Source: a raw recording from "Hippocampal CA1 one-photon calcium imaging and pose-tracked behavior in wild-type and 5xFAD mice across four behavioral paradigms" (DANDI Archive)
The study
A data collection made for asking how CA1 cells represent place, movement, objects and context across days, genotypes (wild type, 5xFAD Alzheimer's model) and treatments (saline, MK-801). Mice explored open fields or did a contextual fear task.

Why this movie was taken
One recording of many, not chosen for what it shows. Wild-type male F35, 13 months, freely explores a round 98 cm arena on day 3 of 3, one day after saline; no injection today. A head-mounted miniscope images dorsal CA1 through a GRIN lens; GCaMP6s brightens as calcium rises in active neurons. Left: fluorescence, fixed contrast. Right: local dF/F above each pixel's 30th percentile, diffuse background removed, black 0 to white +31.6%; field-wide changes show only on the left. 178 frames, 0-59.43 s, starting 200 s into the session; each averages 10 raw frames (about 0.34 s). Pixels 2.29 µm. Authors' motion-corrected, lossily compressed video (blocky texture); one-photon, so out-of-focus light remains. The animal is not shown. Scored rearing: 27.0-27.7, 38.8-40.0, 57.8-58.5 s; middle zone 2.2-3.4, 48.2-55.9 s; otherwise mostly by the wall. Speed (2 s means) 1-18 cm/s.

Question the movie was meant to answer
Which cells change in calcium, when, and does this relate to the mouse's movement, rearing or position?

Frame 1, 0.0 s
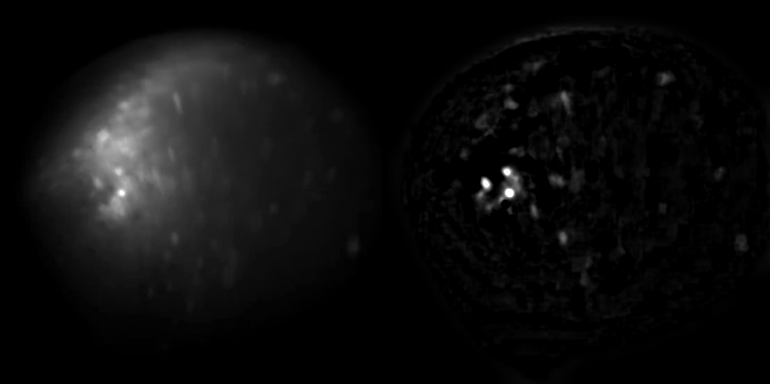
Neurons of dorsal CA1, the hippocampal output region that receives CA3 and entorhinal input, are being filmed in a wild-type mouse moving slowly around a familiar round arena. Most are probably pyramidal cells, but the promoter driving GCaMP6s is not cell-type specific, so interneurons may be among them. In other work, many CA1 pyramidal cells act as place cells: each is silent most of the time, then fires bursts when the animal crosses a particular location, under the control of local inhibitory interneurons. A burst opens voltage-gated calcium channels, and GCaMP6s reports the calcium rise, lagging the spikes and fading over about a second or more, so brightness gives recent activity rather than single spikes. The recording asks which cells become active, and whether that follows running, rearing or position.

At this moment activity is sparse. Three neighbouring compact cells have calcium well above their own baselines, with a weaker halo among them that may be dimmer neighbours or out-of-focus light. A few scattered cells are slightly raised, and the rest sit near baseline. The raw fluorescence is strongest on the flank containing the trio, which probably reflects uneven expression or focus rather than more firing there. The mouse is outside the middle zone and not rearing, but one frame cannot tie the trio to place, nor show whether their calcium is rising or falling.

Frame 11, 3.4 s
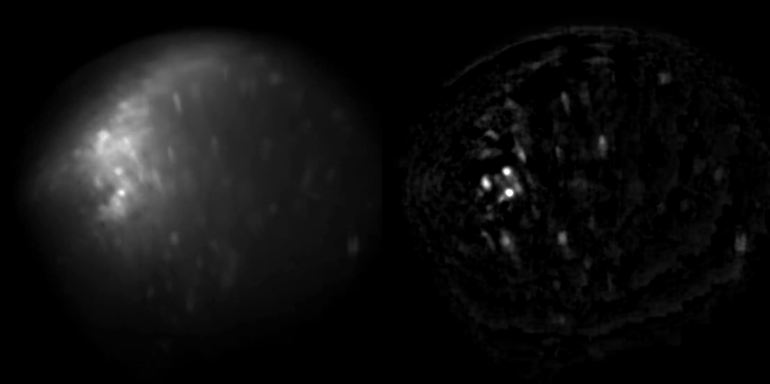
CA1 activity turns over cell by cell while a diffuse, field-wide signal rises with running. Raw fluorescence across the whole field climbs about 16% between the start and 3.4 s, most of it after 2.0 s, when the mouse speeds up from about 3 to 18 cm/s. Out-of-focus neurons and neuropil probably become more active as it runs, though a focus shift could contribute.

A cell away from the trio, near baseline at 1.0 s, has raised calcium by 1.7 s and holds it to 3.4 s, which suggests continued firing rather than one short burst. Its rise starts before the mouse enters the middle zone at 2.2 s, so arrival there did not trigger it; a field on the approach is possible, but one pass cannot show that. A weakly active cell beside the trio fades toward baseline.

The trio looks steadily bright, but that is display saturation. In the raw fluorescence the lower member loses about a quarter of its signal and the outer one also dims, while the upper one brightens briefly around 2 s, so their firing already differs.

At 3.4 s a cell beyond the trio and a thin profile beside it brighten; a rim appearing at the field edge suggests slight tissue movement, so these need confirmation.

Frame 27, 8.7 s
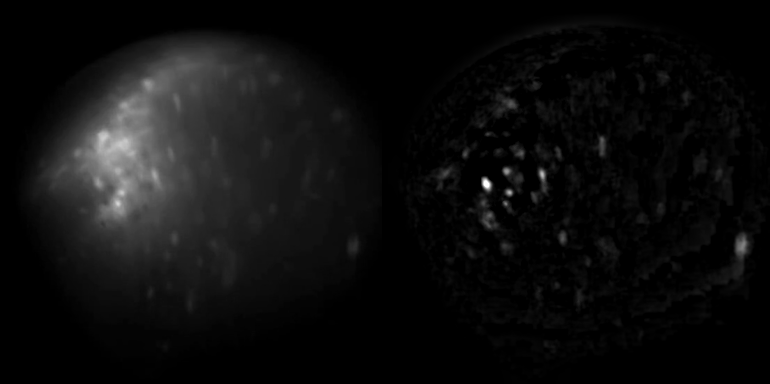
CA1 recruits four cells just after the mouse's sprint ends, and the bright trio splits. Speed drops from about 18 to 2 cm/s after 4 s, and field-wide raw fluorescence peaks near 4.4 s and then falls about 10% by 8.7 s. The diffuse, running-related signal therefore subsides while single cells still join.

One trio member's calcium climbs from 3.4 to 6.0 s and stays high, which suggests continued firing, while the other two fade gradually toward baseline, as expected when spiking slows and calcium is cleared.

Other cells join in turn. One beside the trio, at baseline at 3.4 s, is bright by 4.4 s; a second rises by 5.0 s, and an elongated profile next to the first and a small cell below the trio by 6.0 s. All have dimmed by 8.7 s. Fast onset and slower decay fit bursts. The mouse is by the wall, not rearing, so staggered place fields along its path are possible, but one pass cannot show this. These onsets while it is slow suggest that individual bursts do not need fast running.

The two brightenings flagged at 3.4 s faded as the edge rim vanished, so tissue movement probably contributed.

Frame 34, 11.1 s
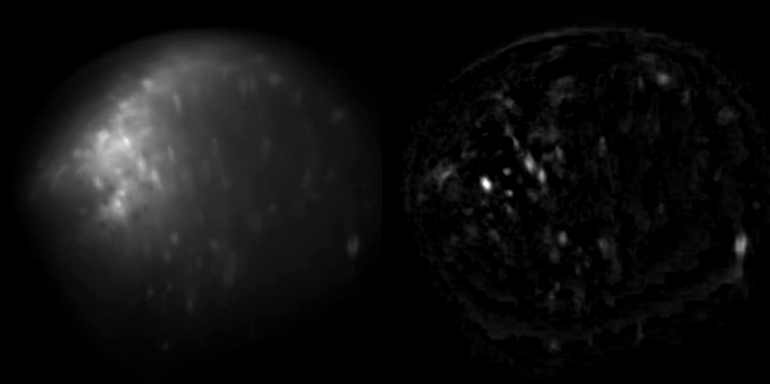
CA1's diffuse signal rises again as the mouse accelerates, while its active set changes and one cell stays high. Field-wide raw fluorescence climbs about 12% between 8.7 and 11.1 s as speed goes from about 13 to 18 cm/s, while the trio shows no such rise. This repeats the rise seen during the first sprint, so running is a better candidate than any single place for the diffuse part.

The trio member that climbed earlier remains strongly bright and declines only slowly in raw fluorescence, so it probably keeps firing. Its two partners dim further, and the diffuse patch below them fades by 10.1 s, consistent with calcium clearance after firing slows. A rounded cell far from the trio, barely raised at 9.4 s, is clear by 10.1 s and remains so at 11.1 s, suggesting a new burst.

Near the trio, a thin oblique profile appears by 10.1 s. Its brightening then spreads lengthwise until a compact spot stands out at 11.1 s beside the elongated cell. Neighbouring cells or processes may have become active in turn, but a change in a blood vessel that shades the fluorescence could look the same. Rims strengthening at the field edge are ambiguous, because they follow overall brightness as well as movement. The mouse is by the wall and not rearing, so rearing did not trigger these changes.

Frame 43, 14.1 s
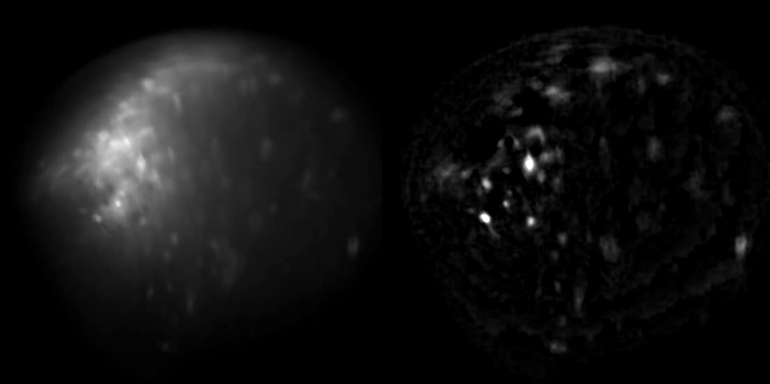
CA1's strongest activity is being handed to other cells. The long-bright trio member holds until about 12.1 s, then dims, so its sustained firing has probably slowed and its calcium is clearing. Meanwhile, one of the two adjacent profiles at the end of the oblique streak climbs to a compact, very bright body by 12.8 s and stays high, while its neighbour and the streak weaken. That divergence favours a firing cell here over the vessel change I raised earlier, though the streak itself remains unexplained.

Below the trio, another cell goes from near baseline at 12.1 s to bright by 13.1 s, also standing out in raw fluorescence. A thin tail brightens with it, possibly a dendrite filling with calcium as spikes spread back into it. A further compact cell appears between 13.4 and 14.1 s. Broader glows toward the field edge are probably out-of-focus activity.

The mouse is by the wall and not rearing, so sequential place fields are plausible but unproven.

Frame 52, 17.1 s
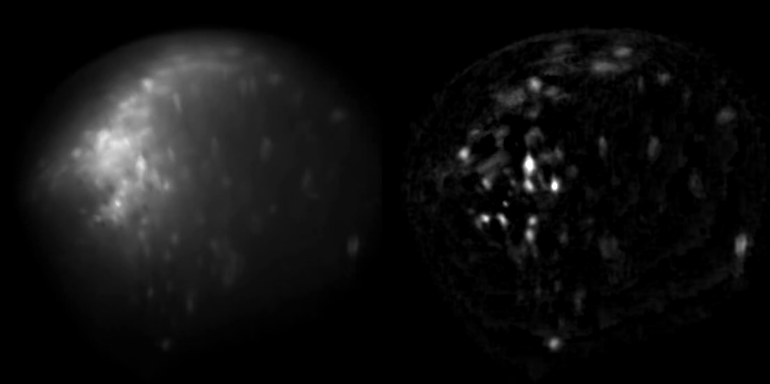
CA1 is recruiting several more cells while one stays high. The very bright compact cell shows little decline over these 3 s, suggesting continued firing, though saturation could hide a slow fall. Two cells farther out rise by 14.8 s. Then, between 15.1 and 15.4 s, a cell beside the bright one jumps from near baseline, peaking around 16.1 s and standing out in raw fluorescence too. A cell directly below the bright one climbs more gradually over the same period. A halo around the fast riser at 16.1 s fades while its body stays bright, so it may be brief dendritic calcium or out-of-focus light.

The tailed cell dims steadily and its tail fades with it, supporting one connected neuron. By 16.8 s a neighbour beside it and an elongated profile farther along become bright.

An oblique band also emerges as an adjacent dark patch shrinks, perhaps a vessel or focus change. The mouse remains by the wall without rearing, so rearing cannot explain this recruitment.

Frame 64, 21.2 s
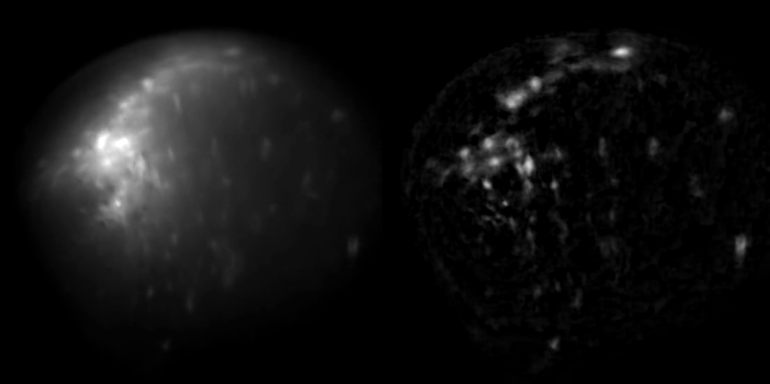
CA1's activity is shifting from the central cells to a group on the brightly expressing flank. The very bright compact cell dims steadily after 18.5 s, so its prolonged firing is probably slowing as calcium is cleared. Its fast-rising neighbour and the cell below it fade too, over seconds rather than abruptly, as GCaMP6s decay would predict.

Within the oblique band, a rounded glow appears by 18.5 s and gains a bright core by 19.1 s, with raw fluorescence rising there too. At least part of that band therefore probably reflects a firing neuron, not only the vessel or focus change I suggested. Smaller neighbours follow by 20.5-21.2 s as the core weakens, while a patch nearer the field edge builds from about 19 s.

Below, bright bodies give way to thin curved profiles at 17.8 s, which may be processes or a slight focus shift. The mouse stays by the wall without rearing, so this handover again needs no rearing; its relation to position remains untested.

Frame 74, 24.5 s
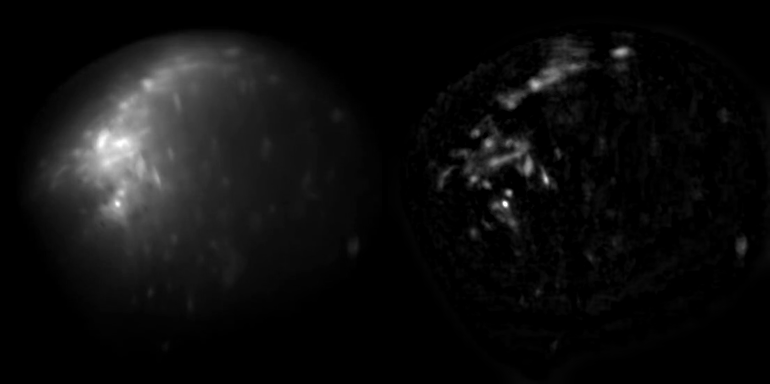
CA1 fires cells that had already been active, while the diffuse signal sinks as the mouse comes almost to rest. Between 21.2 and 21.8 s, a compact cell and an elongated one rise from near baseline together, peaking around 22.2 s. The compact one lies exactly where the lower trio member was, so this is probably that neuron bursting again; the elongated one sits about 13 µm from the cell that fired at 4.4 s and is probably its neighbour. Both lose their extra signal at a similar pace, to a little over half by 24.5 s, which suggests a few further spikes rather than one brief burst.

Between 23.5 and 23.8 s a third cell, just below the compact one, brightens sharply and stands out in raw fluorescence too. It matches the small cell below the trio that fired at about 6 s. Close members of the group active in the first seconds are thus firing again; shared input or a return to a similar place could explain it, but one repeat cannot show either.

Field-wide raw fluorescence falls about 10% as speed drops from about 8 to 2 cm/s, and scattered distant cells sink toward baseline. The oblique band stretches toward the field edge and flank cells blur into linear profiles, so a slight focus or tissue shift may contribute and I would not count these as new firing. The mouse remains by the wall, not rearing.

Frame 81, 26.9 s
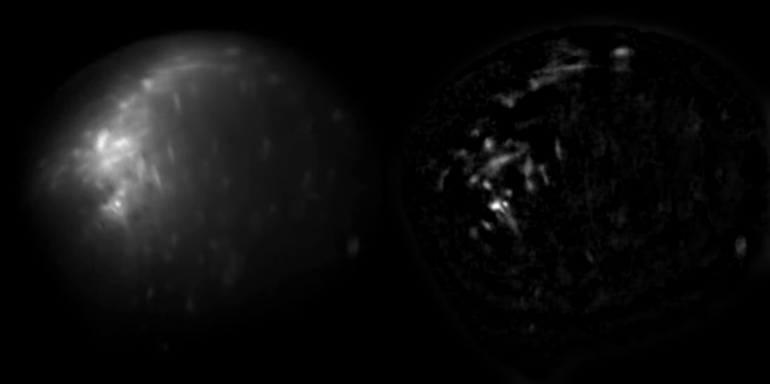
CA1 passes activity between two immediate neighbours while the mouse barely moves. The compact cell that fired near 23.8 s dims gradually over these 2.4 s, as calcium clearance would predict, while the cell beside it, centred about 20 µm away, jumps from faint at 25.5 s to very bright by 26.2 s and remains high at 26.9 s. Their different time courses and centres argue for separate neurons rather than one spreading glow. Thin streaks leading away from the new cell sharpen as it brightens, possibly dendrites carrying back-propagated spikes, although a diffuse patch was already there and a rim appearing at the field edge suggests a slight shift.

The elongated cell of the 21.8 s pair continues to fade, and a thin profile above it rises only at 26.9 s, so a burst there needs confirmation. The oblique band thins and dims, and field-wide raw fluorescence falls a further 8%, in keeping with a speed of only 1-2 cm/s.

The new cell rises up to about a second before rearing is scored at 27.0 s. It could relate to preparing to rear or to position at the wall, but one coincidence cannot distinguish these from chance. Its burst at near rest again suggests that single cells can fire when the running-related signal is low.

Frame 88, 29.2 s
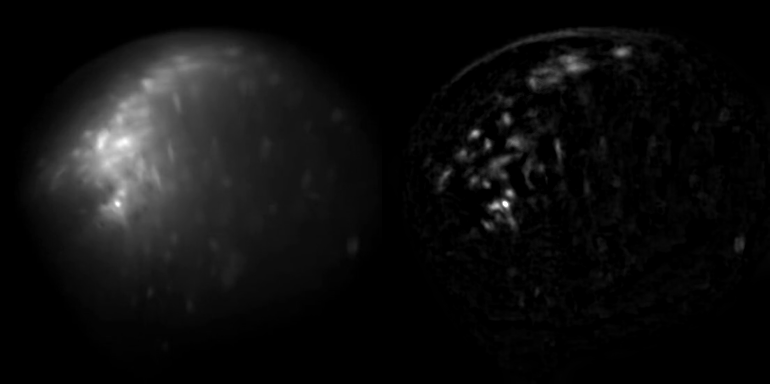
CA1's strongest activity returns to a cell that fired before, as running brings the diffuse signal back. As the cell that led at 26.9 s dims, the small body beside it brightens by 27.5 s and stays very bright through 29.2 s, standing out in raw fluorescence too. It lies exactly where the 23.8 s cell was, so this is most likely the same neuron firing again. The streaks leading away fade only slowly, so I cannot assign them to one neuron.

The small body's main rise falls within the rear (27.0-27.7 s) and outlasts it, partly because GCaMP6s decays slowly, but its earlier bursts came without a rear. A flank cell, faint at 27.5 s, is bright by 28.2 s and remains so, its onset falling around the rear's end. Both could reflect rearing or place at the wall, but such turnover also occurred without rearing.

Field-wide raw fluorescence is near its low at the start of the rear, then rises about 13% by 29.2 s as the mouse accelerates to 17 cm/s, so it follows running more than rearing. From 28.2 s the oblique band breaks into rounded patches and the paired profiles bend and fade. Tissue or focus shift, perhaps from head movement, probably contributes, so a further flank cell that appears only around 28.9-29.2 s needs confirmation.

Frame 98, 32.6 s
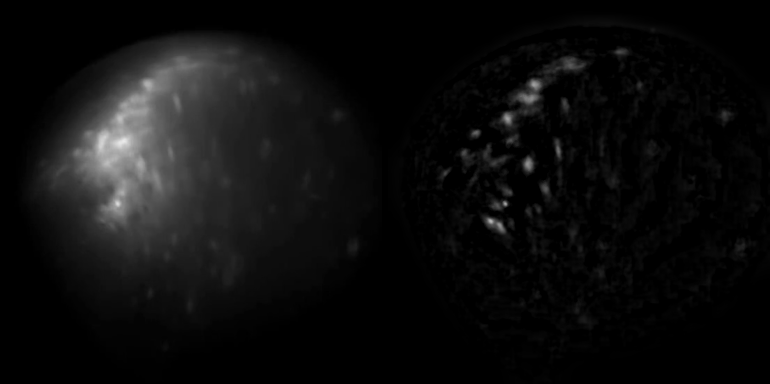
CA1 moves activity from the central cell to several others, some of them returning. The small body that led at 29.2 s fades to a faint spot by 32.6 s, as calcium clearance would predict once firing slows. Just below it, an elongated cell builds from about 30.2 s and is still bright. A cell at the inner end of the oblique band brightens between 29.2 and 29.9 s, then dims only slowly; it is the flank cell that first rose near 14.8 s.

A thin curved profile gains a compact body by 29.9 s that persists as its tail fades. The body sits where the very bright compact cell of 12.8-18.5 s was, so that neuron is probably firing again, more weakly. The patch between two flank cells builds gradually, suggesting several or out-of-focus neurons.

The upper flank cells stay bright as the edge rim weakens, which supports real activity there, including the cell I had left unconfirmed. Fine profiles reshape at 32.6 s, so I would not count those as firing.

The diffuse field-wide signal peaks near 29.9 s, about a second after the fastest running, and drops about 9% by 32.6 s as the mouse slows from 17 to 3 cm/s. It is by the wall without rearing, so none of these onsets coincides with a rear.

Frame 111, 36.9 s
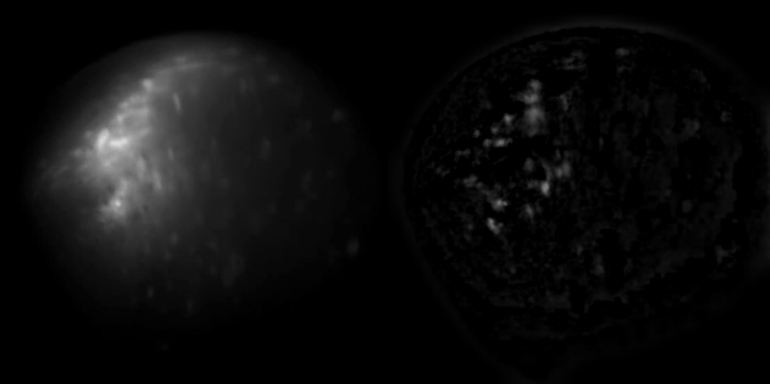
CA1 falls to its quietest state so far as the mouse stands almost still, interrupted by one strong burst. Field-wide raw fluorescence drops about 13% from 32.6 to 36.9 s, to the lowest level yet, and strongly raised cells nearly disappear, while speed is only 1-3 cm/s. The fall fits less input and neuropil activity at rest.

Within it, a cell beside the compact body that persisted after 29.9 s goes from faint at 32.6 s to very bright by 33.2 s. It lies where the elongated profile of about 6 s was, so the same neuron probably fires again, here without fast running or rearing. It then loses half its signal in about 3 s, perhaps slowed by a few further spikes. A thin curved process appears with it, possibly a dendrite, but does not fade in step with the body, so the link is uncertain.

The elongated cell that built up from 30.2 s dims, as does the compact body. On the flank, a diffuse patch forms below the two bright cells by 33.2 s and broadens through 36.3 s, probably out-of-focus neurons. Two rounded neighbours of the bursting cell become clearer at 36.3 s, but the oblique band's outer end breaks into streaks, so tissue or focus shift may contribute.

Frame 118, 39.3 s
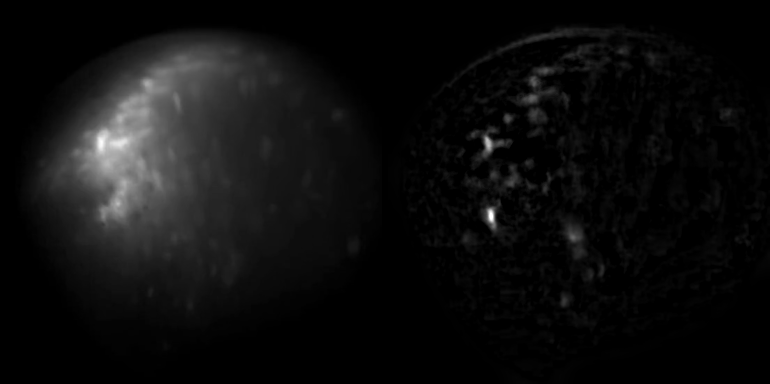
CA1 leaves its quiet state around the second scored rear (38.8-40.0 s), with the diffuse signal and three sites rising at different moments. Field-wide raw fluorescence starts up from its low near 37 s and has gained about 18% by 39.3 s, beginning more than a second before the rear and while speed is still only about 1-3 cm/s, so preparation, arousal or head movement may contribute as well as locomotion.

An elongated cell below the flank group, only moderately raised at 36.9 s, climbs in steps from 37.3 s and is very bright by 38.9 s, suggesting repeated firing that sums calcium rather than one burst. Its rise begins over a second before the rear, so rearing itself did not start it. A flank cell, faint at 38.3 s, rises from 38.6 s and is very bright at 39.3 s, standing out in raw fluorescence too; its onset falls close to the rear's start. A soft glow farther from the flank also builds from 38.3 s, probably out-of-focus neurons.

The curved process and neighbouring bodies fade, as calcium clearance would predict. From 38.6 s the upper image border moves by roughly 6 µm, so the tissue probably shifts under the lens as the animal rears; the flank cell's side branch and the reshaped band need caution. Place at the wall or chance remain possible.

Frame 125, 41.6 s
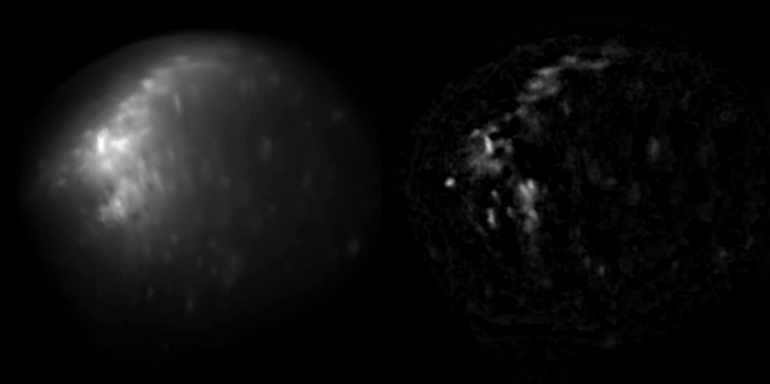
CA1 activates a small group of cells around the end of the rear (scored to 40.0 s), then a broader patch after it. A round cell at the outer edge of the flank, not visible at 39.3 s, is faint at 39.6 s, bright by 40.0 s and only slightly dimmer at 41.6 s. An inner cell follows the same onset, and a smaller one above it appears at 40.0 s. The field-edge rim disappears at that moment and the oblique band resharpens, so tissue settling may exaggerate these rises, but the first two cells began earlier and persist.

From 41.3 s a diffuse glow spreads around the two inner cells, and raw fluorescence rises there too, probably reflecting deeper neurons or neuropil becoming active after the rear.

The elongated cell that led at 38.9 s fades over about 2 s, as calcium clearance would predict, while the flank cell dims more slowly, perhaps still firing. Its side branch outlasts the rim, making a real process or neighbour more plausible. Whether the rear or the animal's place drove these onsets remains unclear.

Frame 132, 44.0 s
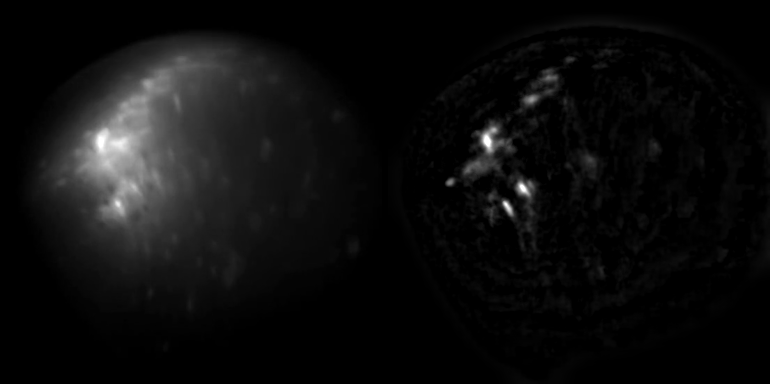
CA1 now concentrates activity in three cells on and below the flank, more than 2 s after the rear ended. The diffuse glow beside the inner cells gains a compact core by 42.3 s, very bright at 43.0 s, while its lower part fades to thin profiles. At least one distinct neuron therefore probably fires within what looked like broad neuropil or deeper activity. Between 42.3 and 43.0 s an elongated cell below it goes from faint to very bright. On the flank, brightness rises again next to the cell that led at 39.3 s, but the new signal is centred about 10 µm from it, so an overlapping neighbour is more likely than a second burst in the same cell. All three are near their peak by 43.3 s and dim little by 44.0 s.

The outer round cell and the small inner bodies fade, as calcium clearance would predict. The field-edge rim returns from 43.0 s as other profiles reshape, so refocusing may exaggerate the shared onset; the elongated cell's rise in raw fluorescence too makes real firing likely there. The field-wide signal falls about 11% over the interval as the mouse slows to about 2 cm/s, so these bursts run against the diffuse trend. The mouse is by the wall, neither rearing nor in the middle zone, so neither explains these rises.

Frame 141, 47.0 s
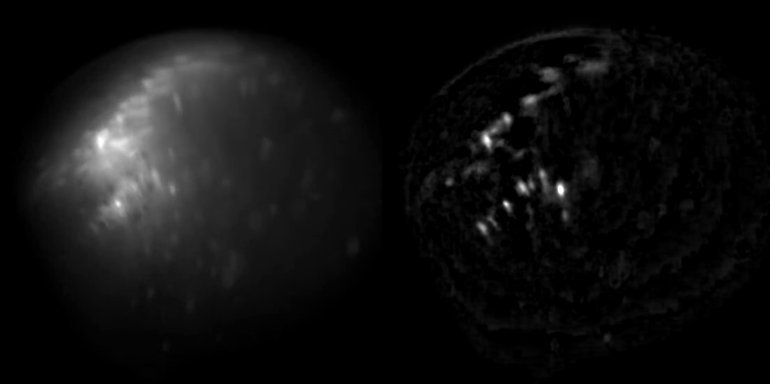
CA1 starts a strong new burst beside the inner cells as the mouse accelerates again. Field-wide raw fluorescence rises about 15% from 45.0 to 47.0 s as speed goes from about 4 to 18 cm/s. Over the same moments a previously quiet cell, faint at 46.0 s, becomes bright by 46.3 s and is still very bright at 47.0 s, standing out far above the diffuse rise. A small spot below it brightens alongside, perhaps a process or a second cell, and an elongated neighbour joins by 47.0 s.

The core that emerged from the diffuse glow dims, and a separate body beside it becomes distinct by 45.7 s, so that glow held at least two neurons. The elongated cell below fades slowly, as calcium clearance would predict, but at about 45.3 s the small cell that led at 27.5-29 s brightens again at its upper end, so two neurons probably overlap there. The flank cell remains high.

The flank's newly bright upper neighbour occupies the place of a cell active at 29-34 s, so real firing is likely although the field-edge rim returns from 46.3 s. The extended outer band and reshaped small bodies at the lower edge could still reflect refocusing. The new burst begins about 2 s before the middle-zone entry at 48.2 s, without rearing; running and an approach-related field both remain possible.

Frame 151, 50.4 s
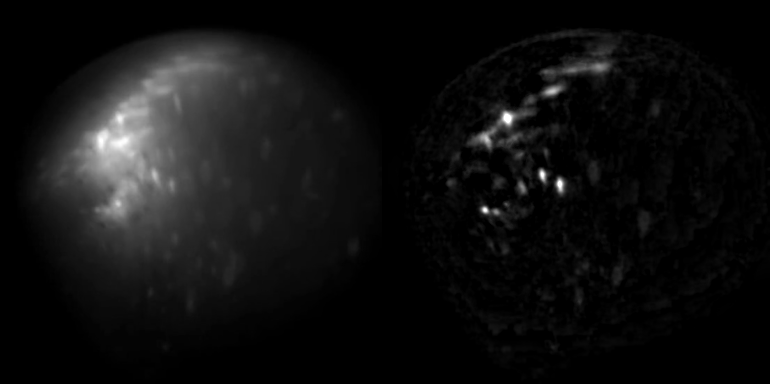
CA1 passes activity along three close neighbours as the mouse enters the middle zone (48.2 s). The elongated neighbour climbs to very bright by 47.7 s while the cell that burst at 46.3 s dims slightly. It lies exactly where the cell that burst at 4.4 s was, so this is probably that neuron again, each time within seconds of an 18 cm/s run and close to a middle-zone visit; two coincidences do not establish tuning.

Between 48.0 and 48.7 s a third cell appears just above the 46.3 s one, centred about 16 µm away, and becomes the brighter of the two while the first keeps fading. Its onset, within about half a second of zone entry, could reflect a field there, though one entry cannot show it.

On the flank, the upper cell rises by 47.7 s and stays very bright even when the edge rim weakens at 48.7 s, which supports real firing. Its lower partner fades gradually, as do the small bodies below.

By 50.4 s the outer band stretches into a streak, and a compact spot with thin profiles appears among the faded lower cells. Several structures reshape together with the rim back, so firing there needs confirmation. The field-wide signal stays high with continued running.

